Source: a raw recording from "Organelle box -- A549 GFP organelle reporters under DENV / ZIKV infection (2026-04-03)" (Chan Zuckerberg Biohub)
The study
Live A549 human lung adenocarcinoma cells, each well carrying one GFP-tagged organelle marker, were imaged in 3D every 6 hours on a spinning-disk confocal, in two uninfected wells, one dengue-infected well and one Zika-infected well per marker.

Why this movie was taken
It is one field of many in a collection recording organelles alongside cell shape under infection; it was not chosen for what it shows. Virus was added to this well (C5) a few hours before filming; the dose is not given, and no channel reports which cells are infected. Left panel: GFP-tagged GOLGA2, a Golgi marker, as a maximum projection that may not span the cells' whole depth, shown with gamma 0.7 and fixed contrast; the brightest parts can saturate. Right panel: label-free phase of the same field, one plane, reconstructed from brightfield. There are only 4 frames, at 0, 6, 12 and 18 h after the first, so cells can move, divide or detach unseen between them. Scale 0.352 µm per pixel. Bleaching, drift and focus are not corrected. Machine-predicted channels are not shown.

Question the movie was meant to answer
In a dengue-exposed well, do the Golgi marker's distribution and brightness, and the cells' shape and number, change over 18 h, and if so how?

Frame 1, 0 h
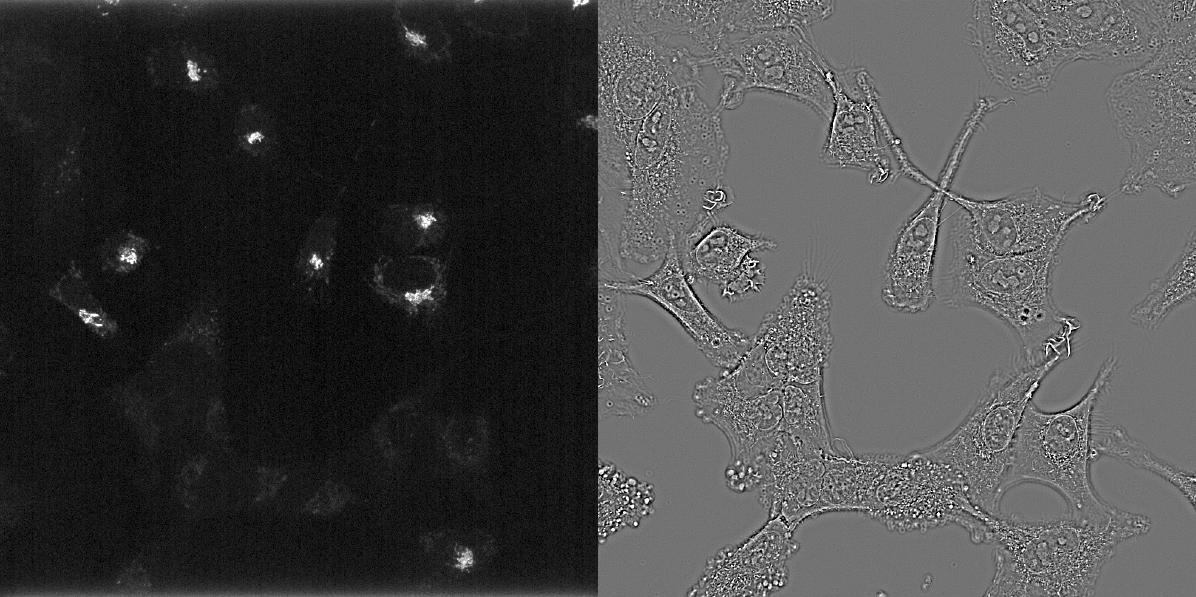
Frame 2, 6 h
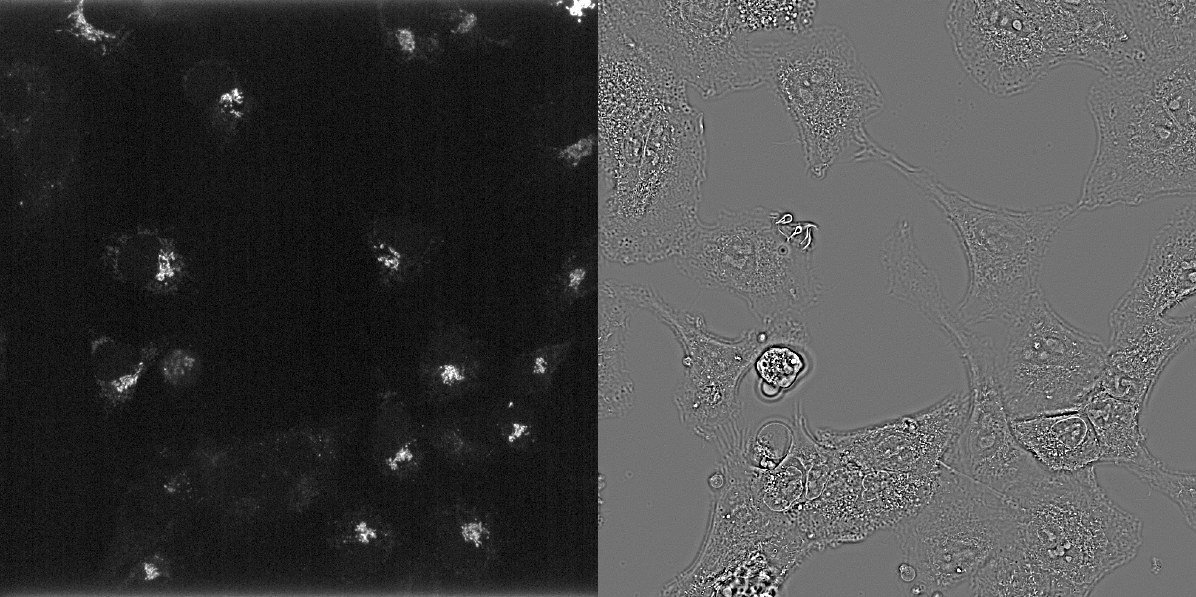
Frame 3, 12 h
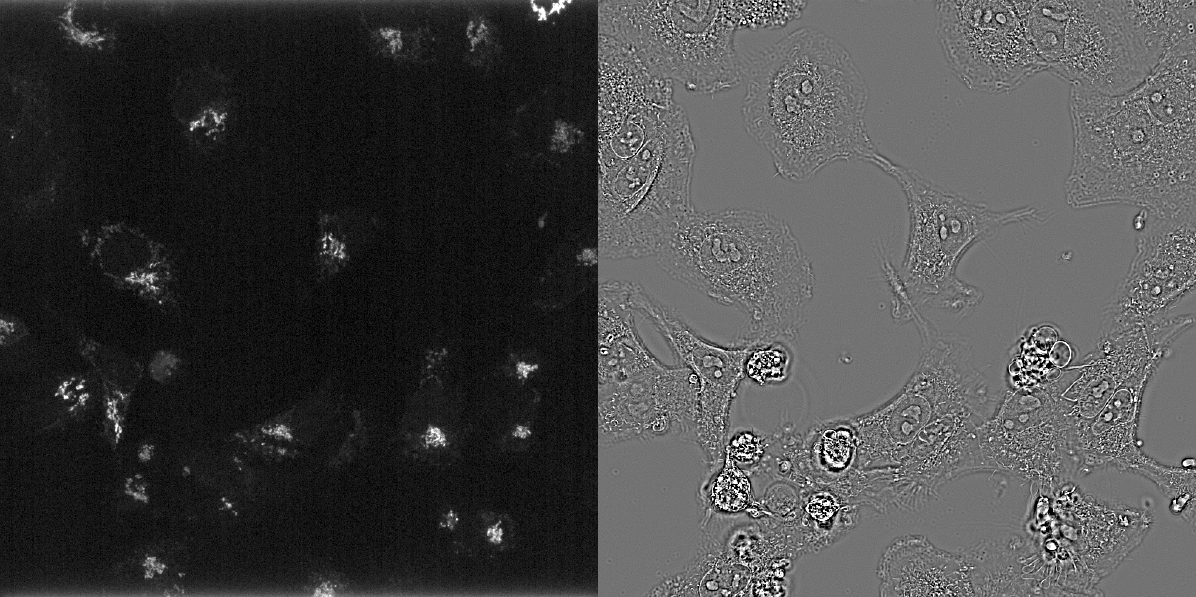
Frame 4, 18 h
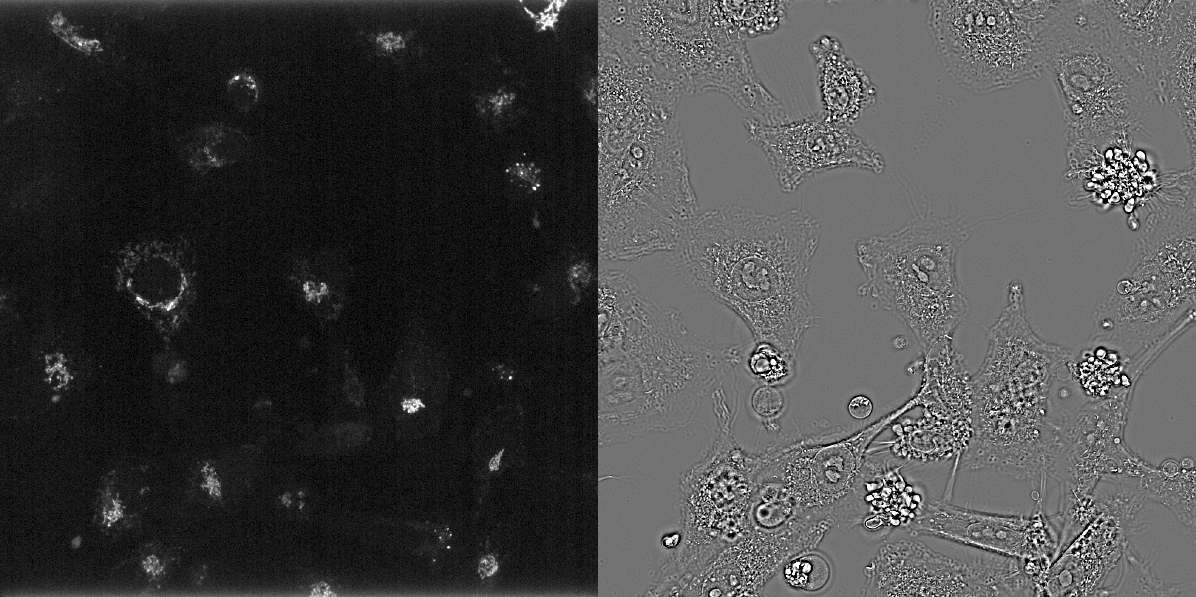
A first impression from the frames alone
A one-sided Golgi becomes a two-tier perinuclear ring: bright inner rim plus a separate outer network. Frames: at 6 and 12 h a bright cluster sits on one side of the nucleus, and a faint arc already traces the rest. At 18 h a thin, bright GOLGA2 rim lies close to the nuclear edge, brightest on one side, with a dimmer punctate or reticular zone outside it and a tail toward the small round cell. A compact ribbon that only spread would not obviously give two zones. Established: nuclear envelope and ER are continuous, the Golgi normally gathers near the centrosome, and microtubules can also grow from the Golgi or nuclear envelope. Inference: the arc may act as a pre-existing track onto which cis-Golgi relocates, through lost centrosomal gathering, nuclear-envelope microtubule nucleation, or GOLGA2 held at ER exit sites around the nucleus. Dengue remodelling of perinuclear ER is one possible trigger, but infection is unmarked. The notes describe the ring; its two zones and the earlier arc are the added points.

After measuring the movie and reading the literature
Golgi spreads partway around the nucleus, also uninfected
In one cell of a dengue-exposed well the Golgi marker changes from a cluster beside the nucleus into a bright arc around about half of it with a dim halo outside; one uninfected cell made an equally long arc, so infection is not required, but long arcs are rare and may be commoner in the exposed well.

What cannot be tested comes first: no channel marks infection, cell cycle, centrosome or microtubules, so every cause below is inference.

The Golgi of most cultured cells is a ribbon gathered on one side of the nucleus. In the left-centre cell of this dengue-exposed field it starts that way and by 18 h lies as a thin bright arc along the nuclear edge. The description is correct for this one cell. Its bright arc measures 72, 72, 84 and 195 degrees at 0, 6, 12 and 18 h: a half ring, with a dimmer rim around the rest.

The two zones are real in the image but weak. On the dim side, signal peaks at the nuclear edge, dips near 2 µm and rises near 4 µm, in 7 of 12 sectors and 6 to 10 when the outline is perturbed. On the bright side there is no gap. Projection of membranes at different heights could produce the zones. Dim signal at 12 h lay about 2.8 µm out, more like the later outer zone than a track for the rim, though that outline is loose.

Is virus needed? One uninfected cell went through 123, 126, 198 and 132 degrees, so a long arc does not require infection and can reverse. That cell, however, had two zones in only 2 of 12 sectors. Separate zones were clear in 3 of 7 hand-picked uninfected cell images and poor or absent in 4. No uninfected cell measured combined both features.

An automatic search over six movies counted bright Golgi objects. Arcs of 180 degrees or more were 3 of 133 in two dengue fields and 3 of 372 in four uninfected fields, indistinguishable (p = 0.19); by eye, 2 and 1 are genuine (p = 0.17). Arcs of 120 degrees or more were commoner in the dengue well, 17 of 133 against 26 of 372 (p = 0.047), and the excess appears after 0 h (p = 0.015). This goes against my reading. It is weak: one dengue well, cells counted repeatedly, and many hits are fragmented clusters. I therefore do not say rings are equally common.

The best account remains ordinary ribbon spreading (about 65%). In RPE1 cells the Golgi extends along the nuclear envelope in S phase, encircles the nucleus in late G2 and recompacts (PMC7290758). Whether this A549 cell was in S or G2 is unknown; nuclear area was too noisy. An effect of exposure is possible (about 20%), but published dengue effects on GM130 are dispersal (PMC8648732) and viroplasms are toroids beside the nucleus (PMC8699624). The spreading is known; the outer zone is the only part left, from one cell.

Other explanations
1. Dengue exposure promotes it: about 20%, raised after the count. For: arcs of 120° or more are commoner at 6-18 h (16 of 109 against 19 of 300) and not at 0 h (1 of 24 against 7 of 72). Published GM130 expansion under dengue and Zika (PMC8648732). Against: a 192-198° arc occurs uninfected; the 180° comparison is not distinguishable (p = 0.17-0.19); published forms are diffuse Golgi, or toroidal viroplasms beside an indented nucleus (PMC8699624). One well, infection unknown, and fragmented Golgi inflates the 120° class.

2. Faint arc as a pre-existing track: about 10%. For: it precedes the rim. Against: at 12 h the dim signal lies about 2.8 µm out and resembles the later outer zone. Not excluded, since the outline is uncertain and a thin marginal line is also visible at 12 h.

3. Nuclear-envelope microtubule nucleation: under 5%; known in muscle and osteoclasts (PMC7725499, abstract only); untested here.

4. Projection or geometry contributing: about 25%, overlapping the others. A ribbon pressed against a rotating or moving nucleus would look the same; zones could be separate heights.

5. Different cell at 18 h: about 7%; nucleoli and neighbours argue against.

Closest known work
Nearest, PMC7290758 (opened at keyword passages): same: compact Golgi extends around the nuclear perimeter in S/G2 in live 3D imaging, then recompacts. Differs: RPE1 cells, no virus; passages read do not describe an outer dim zone. Left as new: only the separate outer zone in A549 with GOLGA2, a weak n = 1 feature also seen in 3 of 7 uninfected cell images.

PMC4834429 (opened at GM130 passages): same: GM130 discussed as a Rab1/Rab2 effector on intermediate-compartment as well as cis-Golgi membranes, a possible basis for the outer network. Differs: NRK cells, no nuclear ring.

PMC10294536 (opened at passages): same: crescent Golgi ribbon at the nuclear periphery, organised by HURP. Differs: mechanism study, no such time course.

PMC8648732 (opened at passages): same: GM130 changes under dengue and Zika. Differs: fuzzy expansion or dispersal in BHK-21, Vero E6 and mosquito cells.

PMC8699624 (opened at passages): same: Zika and dengue reorganise ER and Golgi near the nucleus. Differs: toroid beside the nucleus in SNB19 cells.

PMC11853475 (not opened; caption): Golgi encircles the nucleus in uninfected fibroblast-like cells.

PMC7725499 (not opened; abstract): nuclear-envelope microtubule organisation linking Golgi to nucleus.

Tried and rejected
A first unrolling used hand-read ellipses and a threshold scaled to each nucleus' own scatter. Coverage was unstable (350° at 18 h, 70° at 12 h) and some ellipses were misplaced, so it was replaced by phase-fitted ellipses and a fixed level. Fits at main 12 h and uninfected1_7 12 h remain loose.

Nuclear area as a cell-cycle test failed: not monotonic.

The automatic arc search finds the target, the uninfected 12 h ring and the DENV_8 crescent, but also scores compact clusters and bars: of 6 hits at 180° or more I judged 3 false by eye (a bar between two nuclei, a cluster, and an object in edge glare). Its 120° class is less specific still.

The earlier claim that neither condition differs was dropped because of the count. The claim that uninfected halos match the target was narrowed to 3 of 7 hand-picked images.

